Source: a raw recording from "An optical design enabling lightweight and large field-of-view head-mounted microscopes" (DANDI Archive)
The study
The authors built head-mounted fluorescence microscopes without conventional illumination optics and ask whether such a light, large-field design can record neurons during free behaviour. The Kiloscope used here weighs 1.4 g and has a field about 4 mm across.

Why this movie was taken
It is one excerpt of a Kiloscope recording of one 3-month-old male C57BL/6 mouse freely exploring a circular maze; it was not chosen for any event. About 20 injections of AAV1-syn-jGCaMP7f were made in layer 2/3 of right primary visual and somatosensory cortex, under a 4 mm glass window. jGCaMP7f brightens as calcium rises with firing. Left: one-photon fluorescence, vessels dark. Right: same field, spatially band-passed, minus each pixel's median in this clip, scaled for local brightness; only increases are shown, so steady signal is lost. Lines along vessels are not neuronal signal. No motion or bleaching correction is stated. The clip has 148 frames over 0-59.51 s, about 0.4 s apart, each averaging 12 raw frames (14230-16005 of 36596), so faster changes are blurred. Margins are cropped; scale is not recorded; orientation may be rotated or mirrored. The maze video is not shown and no stimulus is stated.

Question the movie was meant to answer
Can activity of individual neurons be seen across this field as the mouse moves freely, and if so where and when does it change?

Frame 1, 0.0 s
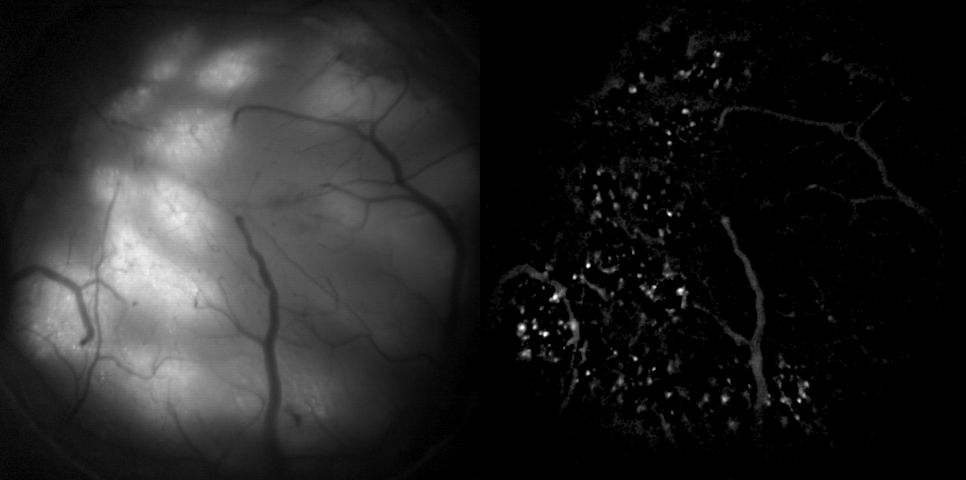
Excitatory and inhibitory neurons of layer 2/3 in visual and somatosensory cortex form the system here, made visible by jGCaMP7f driven from the synapsin promoter. When such a neuron fires, voltage-gated channels admit calcium, which binds the indicator and brightens it; the signal outlasts the spikes, so each 0.4 s frame reports recent firing, not single spikes. Layer 2/3 cells usually fire sparsely, and movement and arousal shift their activity. The experiment asks whether individual cells can be followed while the mouse explores freely.

Many neurons appear to be above their own clip median already: compact, roughly soma-like spots are scattered through the strongly labelled cortex, with a bright group beside the curved vessel at the edge of the labelled zone and another near the base of the long central vessel. Weakly labelled cortex shows almost none, which probably reflects sparse indicator expression there, not silence. Because one-photon light mixes in out-of-focus neuropil, some spots may combine several cells.

Blood absorbs light, so vessels are dark in the raw view. The thick vessels' outlines nevertheless exceed the median because the cortex around them is 6-10% dimmer than its clip median, which makes a dark vessel stand out less; relative to their surroundings the thick vessels are about as dark as usual. Such outlines therefore report low fluorescence across the tissue, not vessel or neuronal events.

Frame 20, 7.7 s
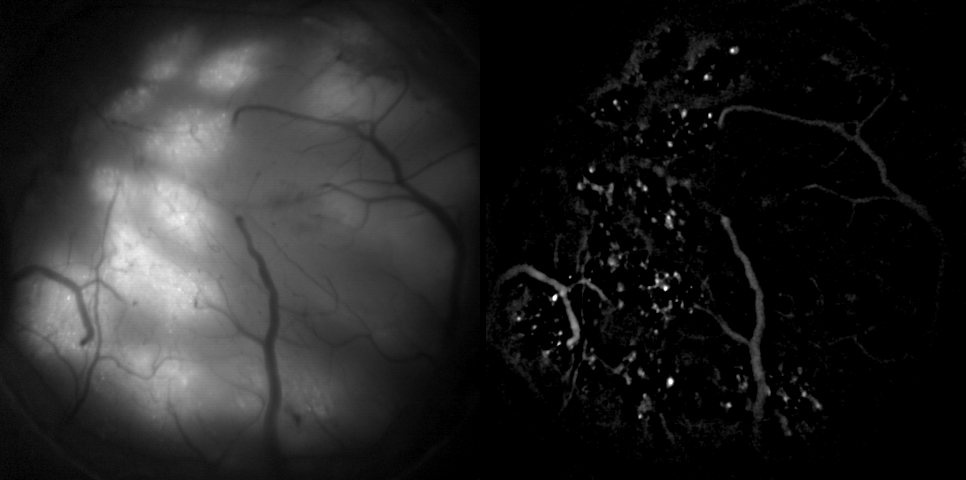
Layer 2/3 neurons are turning over in activity, with different cells rising and falling at different times. The group enclosed by the curved vessel loses most of its strong signal within about 1–2.5 s, consistent with firing falling and calcium being pumped out. A compact source beside that vessel dips to about half by 2.0 s, then recovers fully by 7.7 s. Nearer the lower edge of the labelled cortex, another source is up by 4.0 s, strongest around 6.5 s and still bright at 7.7 s. Because jGCaMP7f decays faster than this, the cell probably fired repeatedly. A small cluster between the two large vessels dims and then brightens again, while a lone source emerges near the far upper edge by 5.7 s.

These mismatched time courses argue against shared drift as the sole cause, though mixed neuropil remains possible. The thin branch and fine oblique vessels stand out together at 5.3 s because they become about 10% less dark; the thick vessels hold their relative darkness and nothing shifts sideways. The fine set is therefore probably arterioles briefly holding less blood. Without behavioural video, none of this can be tied to an action.

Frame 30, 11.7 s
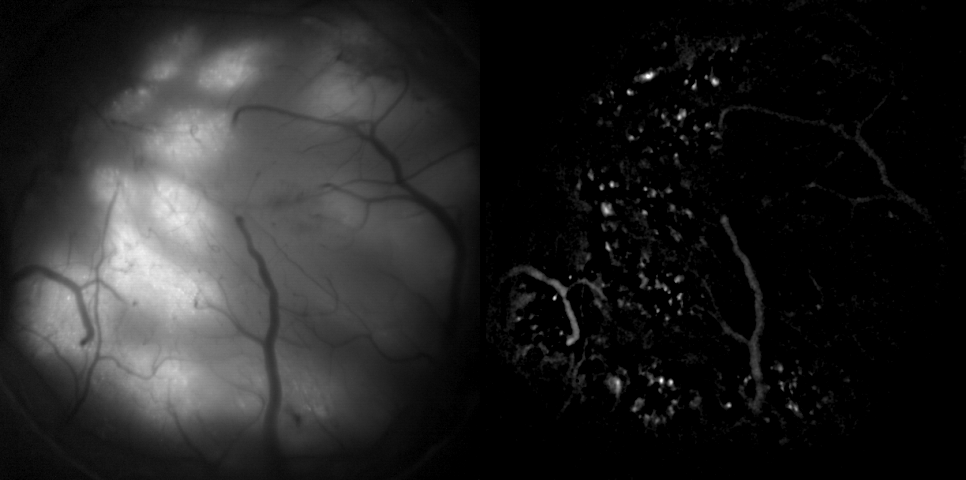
Layer 2/3 activity shifts from the cortex enclosed by the curved vessel toward the upper and lower labelled cortex. Within the enclosed patch, a broader source peaks at about 8.5 s beside the vessel's lower end and is nearly gone by 10.9 s, a time course that fits a brief burst followed by calcium clearance. The persistent compact source on the vessel's inner side weakens steadily to less than half by 11.7 s. Near the lower edge, the long-lasting source falls to about half its earlier peak as a close neighbour rises from about 9.7 s, so these probably are two cells with different onsets. Higher up, a source builds from 10.1 s, peaks near 10.9 s and then declines.

By 11.7 s an elongated source at the upper edge and a diffuse one near the lower margin have emerged; their shapes suggest several cells or neuropil. The far vessel tree's outline fades between 10.1 and 11.3 s as the cortex around it brightens by about 3%, while the arterioles darken by about 10%, probably dilating. Their wider shadows explain the faint haze beside the thin branch, but not neighbouring sources with different timing.

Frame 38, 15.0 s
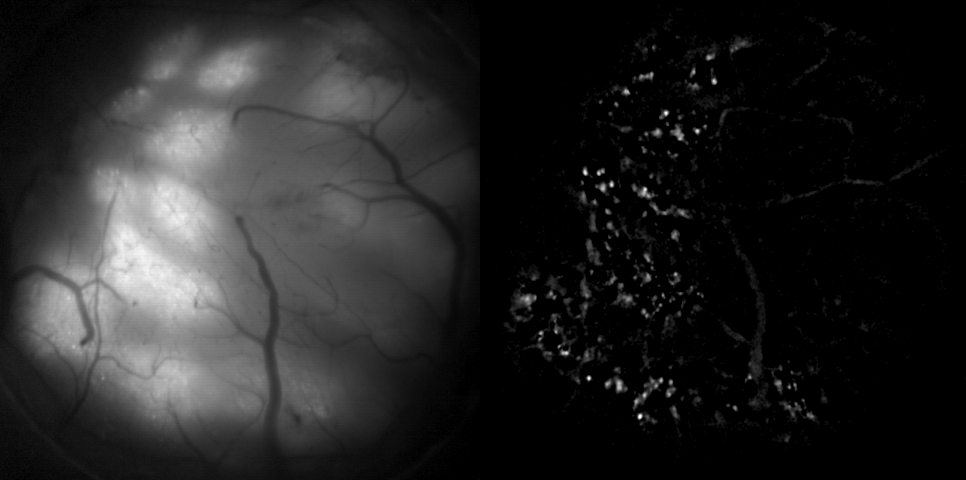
Layer 2/3 activity returns to the cortex enclosed by the curved vessel, while a separate compact group switches on near the upper end of the thin branch. Both start between 12.1 and 13.0 s. The compact group stays strong until 13.8 s and is weaker but still visible at 15.0 s, suggesting several neighbouring cells fired over about a second before calcium clearance overtook new entry. A source at the curved vessel's tip follows a similar course, whereas others within the patch remain up at 15.0 s. The elongated source at the upper edge stays bright through 13.8 s, then fades to less than half.

These bursts accompany a rise of about 7% in fluorescence across the whole field between 12.5 and 14.6 s, in labelled and weakly labelled cortex alike. Thin vessels stand out together at 13.4–13.8 s and mostly disappear by 14.6 s: the arterioles lose about 13% of their darkness while veins hold theirs and nothing shifts sideways, so brief narrowing is a better explanation than tissue movement. Less blood absorbs less light, which may add to the shared rise. The compact group was already bright at 13.0 s and outlasts the arteriole change, so neuronal calcium remains the better explanation there.

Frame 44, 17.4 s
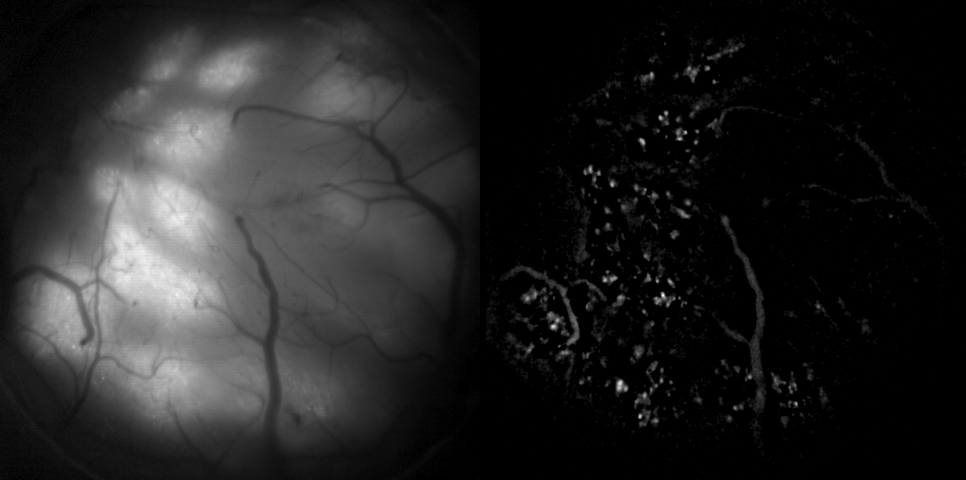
Layer 2/3 firing moves away from the groups active at 15.0 s and toward other cells. The compact group near the upper end of the thin branch keeps fading, and the sources around the curved vessel's lower end are mostly lost by 15.8 s, as expected when calcium clearance outpaces entry. In the upper labelled cortex one cluster peaks at about 15.8 s, and a close neighbour is strongest at 16.2–17.0 s. A small cluster between the two large vessels strengthens at 16.2–17.0 s. These staggered peaks suggest separate cells or small groups, not one shared rise. A source near the lower edge stays bright throughout, probably from repeated firing.

The curved vessel's outline jumps up at 16.6 s and persists as the cortex around it dims by 3–4%, so it reports lower tissue fluorescence, not movement. The arterioles darken by about 15% by 17.4 s, probably dilating, and their extra absorption may contribute to that dimming. Sources just inside the curved vessel brighten by 17.4 s against this general loss, so renewed neuronal calcium is plausible there.

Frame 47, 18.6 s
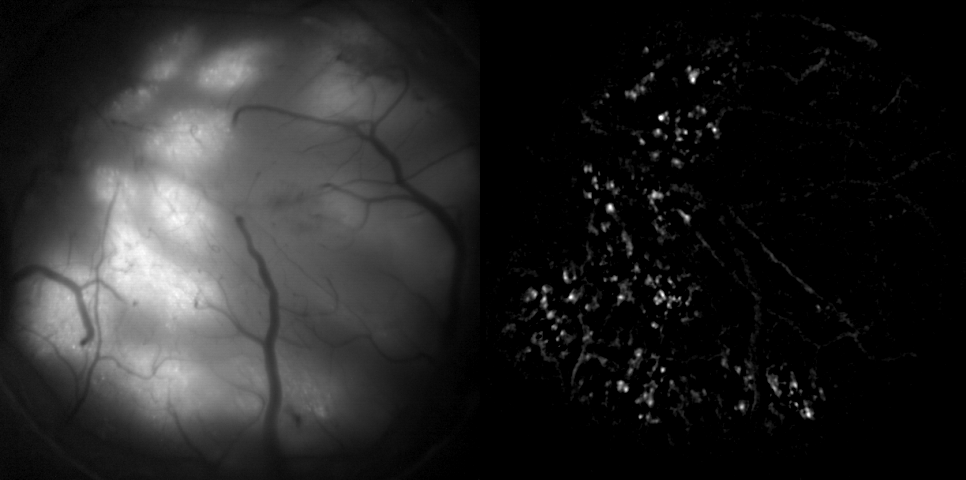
Layer 2/3 activity spreads instead of moving on: new cells join across the labelled cortex while many earlier ones stay up. Just outside the curved vessel, a ring-like source is faint at 17.8 s and clear by 18.2 s, and a neighbour strengthens through 18.6 s. A compact source in the middle of the labelled cortex and another beside the hooked vessel tip both switch on by 18.2 s. The group beside the base of the central vessel builds up and is strongest at 18.6 s. Such shared recruitment could reflect a change in arousal or movement, but that is a guess.

The whole field also brightens by about 4% between 18.2 and 18.6 s in weakly labelled cortex, and the curved, central and far vessels' outlines fade accordingly; sources inside the curved vessel persist as its outline goes. The thin branches emerge because the arterioles swing from about 15% darker than usual at 17.4 s to 9% lighter at 18.6 s, probably narrowing quickly. Reduced absorption may add to the field-wide rise, but several new sources were already up at 18.2 s.

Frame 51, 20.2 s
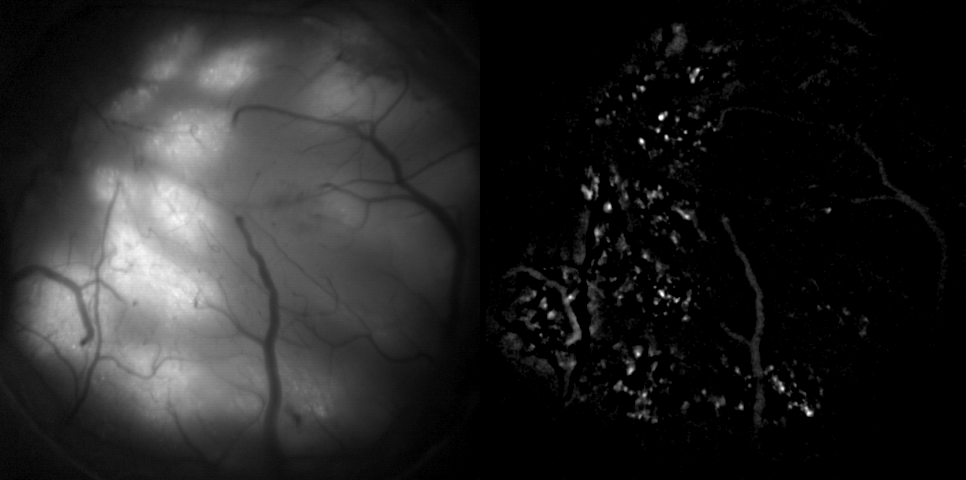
Layer 2/3 keeps most of its recently recruited neurons active while a few exchange roles. A compact source below the upper end of the thin branch and the small cluster between the two large vessels stay bright throughout, probably through repeated firing. The source beside the curved vessel peaks around 19.0–19.4 s and weakens by 20.2 s. Near the lower edge, one pair declines after 19.0 s as a neighbour just above it strengthens at 19.4–19.8 s, so separate cells probably fired in turn. Even weakly labelled cortex shows a small source near the far vessel's side branches at 19.8–20.2 s, possibly a sparsely labelled neuron.

The arterioles reverse: thin oblique branches vanish by 19.4 s, and by 20.2 s the arteriole tree is about 20% darker than usual, probably dilated, about 2.5 s after the spread of activity began. The curved, central and far vessels' outlines build as the whole field loses about 5% of its fluorescence, which greater blood absorption could help explain. The broad bands now flanking the thin branch run along this darkened arteriole and are edges of its shadow, not neuropil activity.

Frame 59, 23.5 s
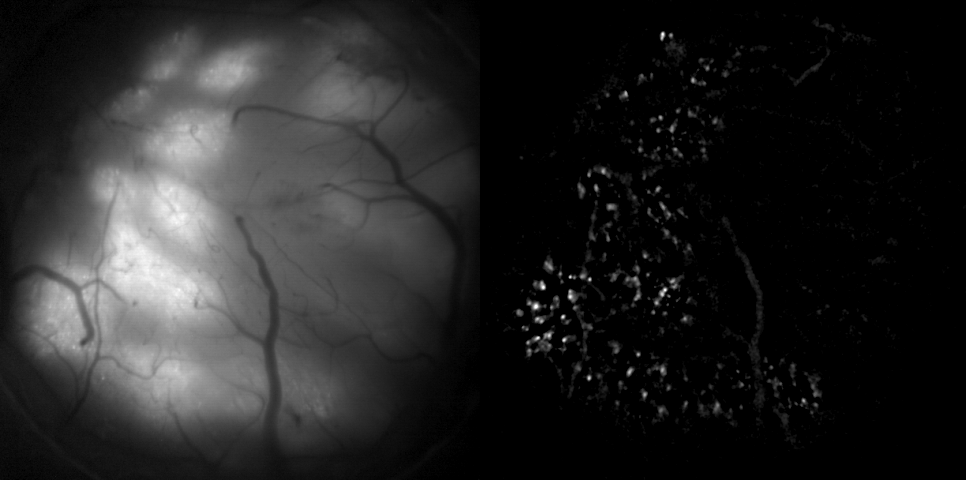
Layer 2/3 activity becomes concentrated in the cortex enclosed by the curved vessel as earlier cells quieten. The compact source below the thin branch's upper end weakens after 20.6 s, and the group beside the central vessel's base is also dimmer by 21.5 s, as expected when calcium clearance overtakes entry. The source near the far vessel's side branches fades over the same time, in keeping with a brief transient in a sparsely labelled neuron.

Between 22.3 and 23.1 s many compact sources brighten together inside the enclosed patch and remain up at 23.5 s, probably neighbouring neurons recruited by shared input. The patch's overall fluorescence rises by more than 8% from 21.5 to 23.5 s, against about 2% in weakly labelled cortex, so the event is local. The curved vessel's outline vanishes in the same step because the tissue around it brightens. The arterioles meanwhile return from about 11% darker than usual to near normal, revealing the thin branch, with no sideways shift. A close pair at the upper edge is on from 22.7 s, bright at 23.1 s and already weaker at 23.5 s, a separate time course that also fits local firing. The broad bands beside the thin branch disappear by 21.5 s as the arteriole tree lightens.

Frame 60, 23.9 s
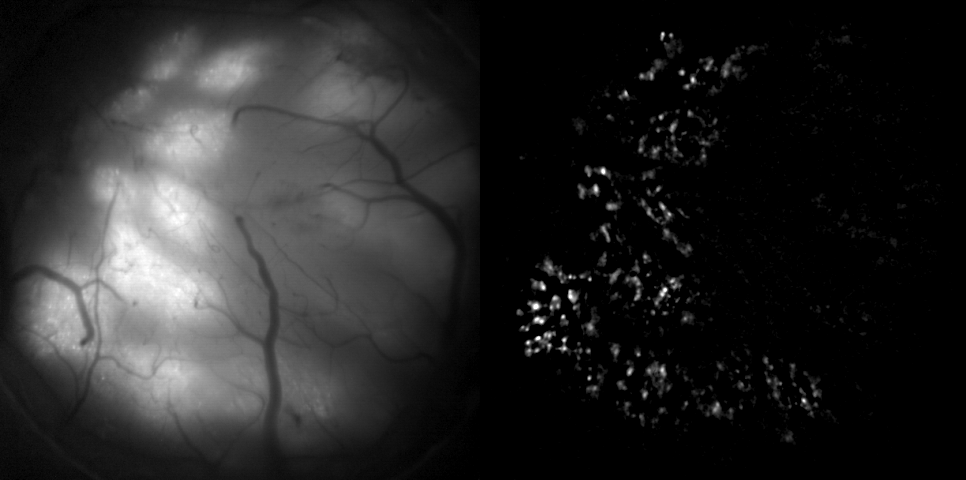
The whole cortex in view brightens at once: in this single 0.4 s step, fluorescence rises by about 5% in strongly labelled, weakly labelled and even vessel-covered regions. Such uniformity could come from broad neuropil calcium scattered through the tissue, as with a change in arousal or movement, but a change in illumination or focus would look similar, and this frame cannot separate them. The arterioles darken slightly, so loss of absorbing blood does not explain it. The thin branch and central vessel lose their outlines because brighter surroundings make dark vessels stand out more; the tissue does not shift sideways.

Layer 2/3 neurons in the cortex enclosed by the curved vessel hold their raised activity, since the same compact sources stay bright in the same places and had risen before this step. Calcium entry there probably still keeps pace with clearance. Toward the upper edge, several sources brighten by 10–14%, well beyond the shared 5%, so neighbouring cells or neuropil probably joined in. Broader patches near the lower edge are less certain. The paired source in the middle of the labelled cortex keeps its shape and position, which fits continuing calcium signal.

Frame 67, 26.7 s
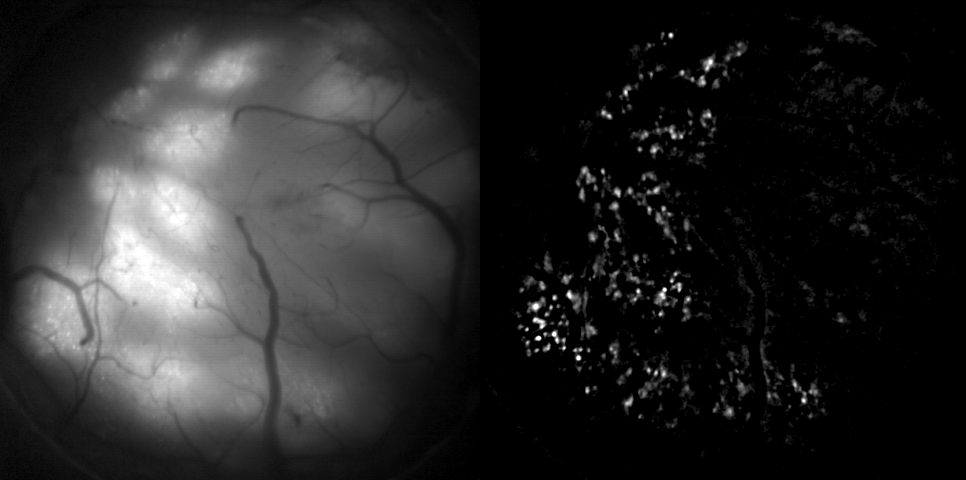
Layer 2/3 neurons in the cortex enclosed by the curved vessel sustain their raised activity, now for over three seconds. Because jGCaMP7f signals halve in roughly 0.3 s in mouse visual cortex (PMC10060165), repeated calcium entry probably maintains it. Individual sources change unequally: several along the patch's lower edge weaken by 25.9 s, while a compact source just beyond the vessel's tip builds from 24.3 s and holds from 25.5 to 26.7 s, probably a newly recruited neuron. The pair in the middle of the labelled cortex stays bright, with small neighbours strengthening from 25.1 s.

The broad patch near the lower edge shrinks to smaller, weaker sources by 25.9 s, so it probably included neuropil.

Field-wide fluorescence stays high and peaks again near 26.7 s, when bright tissue rims line the central vessel. Oblique arterioles stand out at 25.1 s and are gone by 25.9 s: they lose about 13% of their darkness, regain it, and lighten again by 26.7 s, while the veins hold theirs. This suggests quick changes in arteriolar blood volume, each lightening accompanied by a brighter field. The enclosed group and middle pair outlast these swings, so calcium remains the better explanation there.

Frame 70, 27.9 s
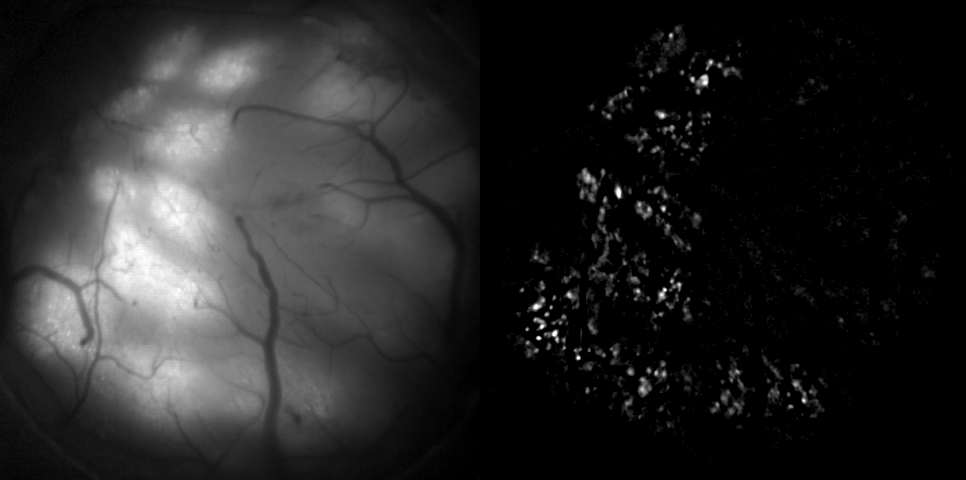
Layer 2/3 activity broadens again: the group enclosed by the curved vessel stays up but weakens in part, while a few cells elsewhere strengthen. A compact source beside the thin branch's upper end, modest through 27.1 s, is among the brightest by 27.5 s and holds to 27.9 s, probably one neuron firing repeatedly. At the upper edge, one source gains as its close neighbour dims, which suggests separate cells. The newly recruited source beyond the curved vessel's tip remains up but weaker, while the pair in the middle of the labelled cortex persists.

The whole field dims by about 5–6% between 26.7 and 27.9 s, in weakly labelled cortex as much as in the enclosed patch, so part of the enclosed group's loss is shared and not local. In the same second the arterioles swing from about 11% lighter to 11% darker than usual, probably dilating, so more blood may absorb more light. The bands that return beside the thin branch are edges of this darker arteriole, and its shadow may reshape sources close by. The rise of the thin-branch source and of a compact source in the upper labelled cortex runs against the general dimming, which fits calcium entry.

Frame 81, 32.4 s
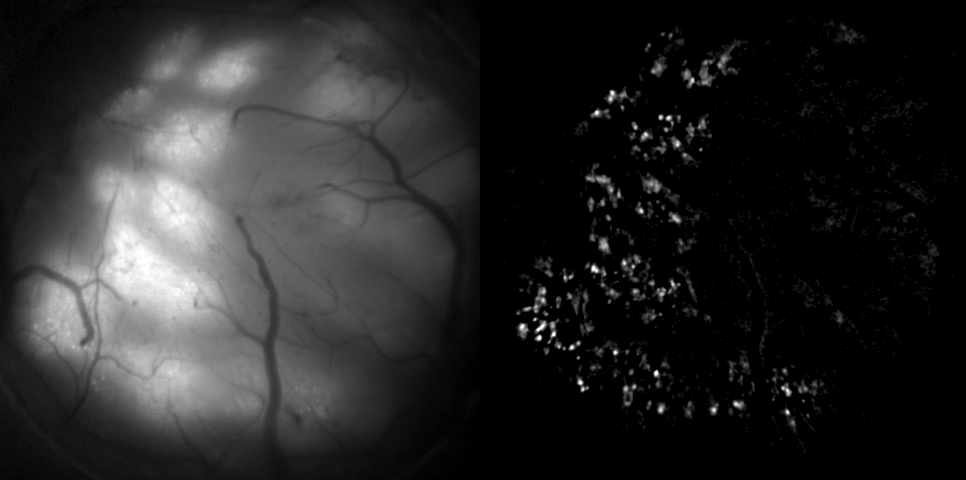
Layer 2/3 activity passes from cells around the thin branch back to the cortex enclosed by the curved vessel. The compact source near the thin branch's upper end stays bright to 28.7 s, then fades stepwise and is weak by 31.6 s. This gradual loss fits dwindling firing with continued calcium clearance, and supports a neuronal source.

The enclosed group is dimmer at 29.6–30.0 s, then regains strength. A broader source there is up by 30.8 s, strongest around 31.6 s and weaker by 32.4 s, just as compact neighbours near the patch's outer lower edge become brightest. These unequal courses suggest separate cells recruited in turn. The small cluster between the two large vessels persists but weakens after 30.8 s, while compact sources along the lower margin strengthen by 31.6 s.

The broad bands beside the thin branch have gone by 30.8 s, and fine lines along the branch and central vessel emerge by 32.4 s. Over this time the arterioles go from about 13% darker than usual to 5% lighter and the field brightens by 3–4%, so altered blood absorption may add slightly to the latest rises, though not to their order.

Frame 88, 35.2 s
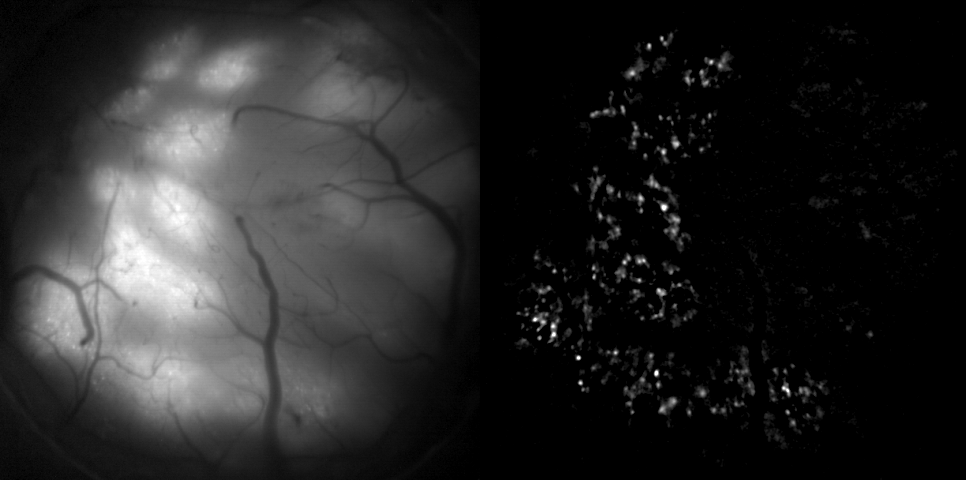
Layer 2/3 activity narrows: after a brief field-wide peak, several groups quieten while a few cells take over. Fluorescence across labelled and weakly labelled cortex climbs to its highest so far at 33.2–33.6 s and falls by about 8% in weakly labelled cortex by 34.8 s. In the cortex enclosed by the curved vessel, many sources weaken between 33.2 and 34.0 s and stay lower, although a few remain bright. The sources at the outer edge of the upper labelled cortex fade over the same period, as does a close pair further inside. Calcium clearance overtaking entry fits, but part of this loss is shared by the whole field, and the arterioles darken by about 9% by 34.8 s.

Between the thin branch's upper end and the top of the central vessel, a broad source dims as a compact neighbour climbs from 33.2 s, becoming strongest at 34.8–35.2 s, against the general dimming. This is probably a separate neuron firing repeatedly. Another compact source, just beyond the curved vessel's tip, appears by 34.0 s and persists, while one near the lower edge stays bright throughout.

Bands beside the central vessel strengthen to 33.6 s and then weaken with the field, so they are brighter tissue lining a dark vein, not a shift in position.

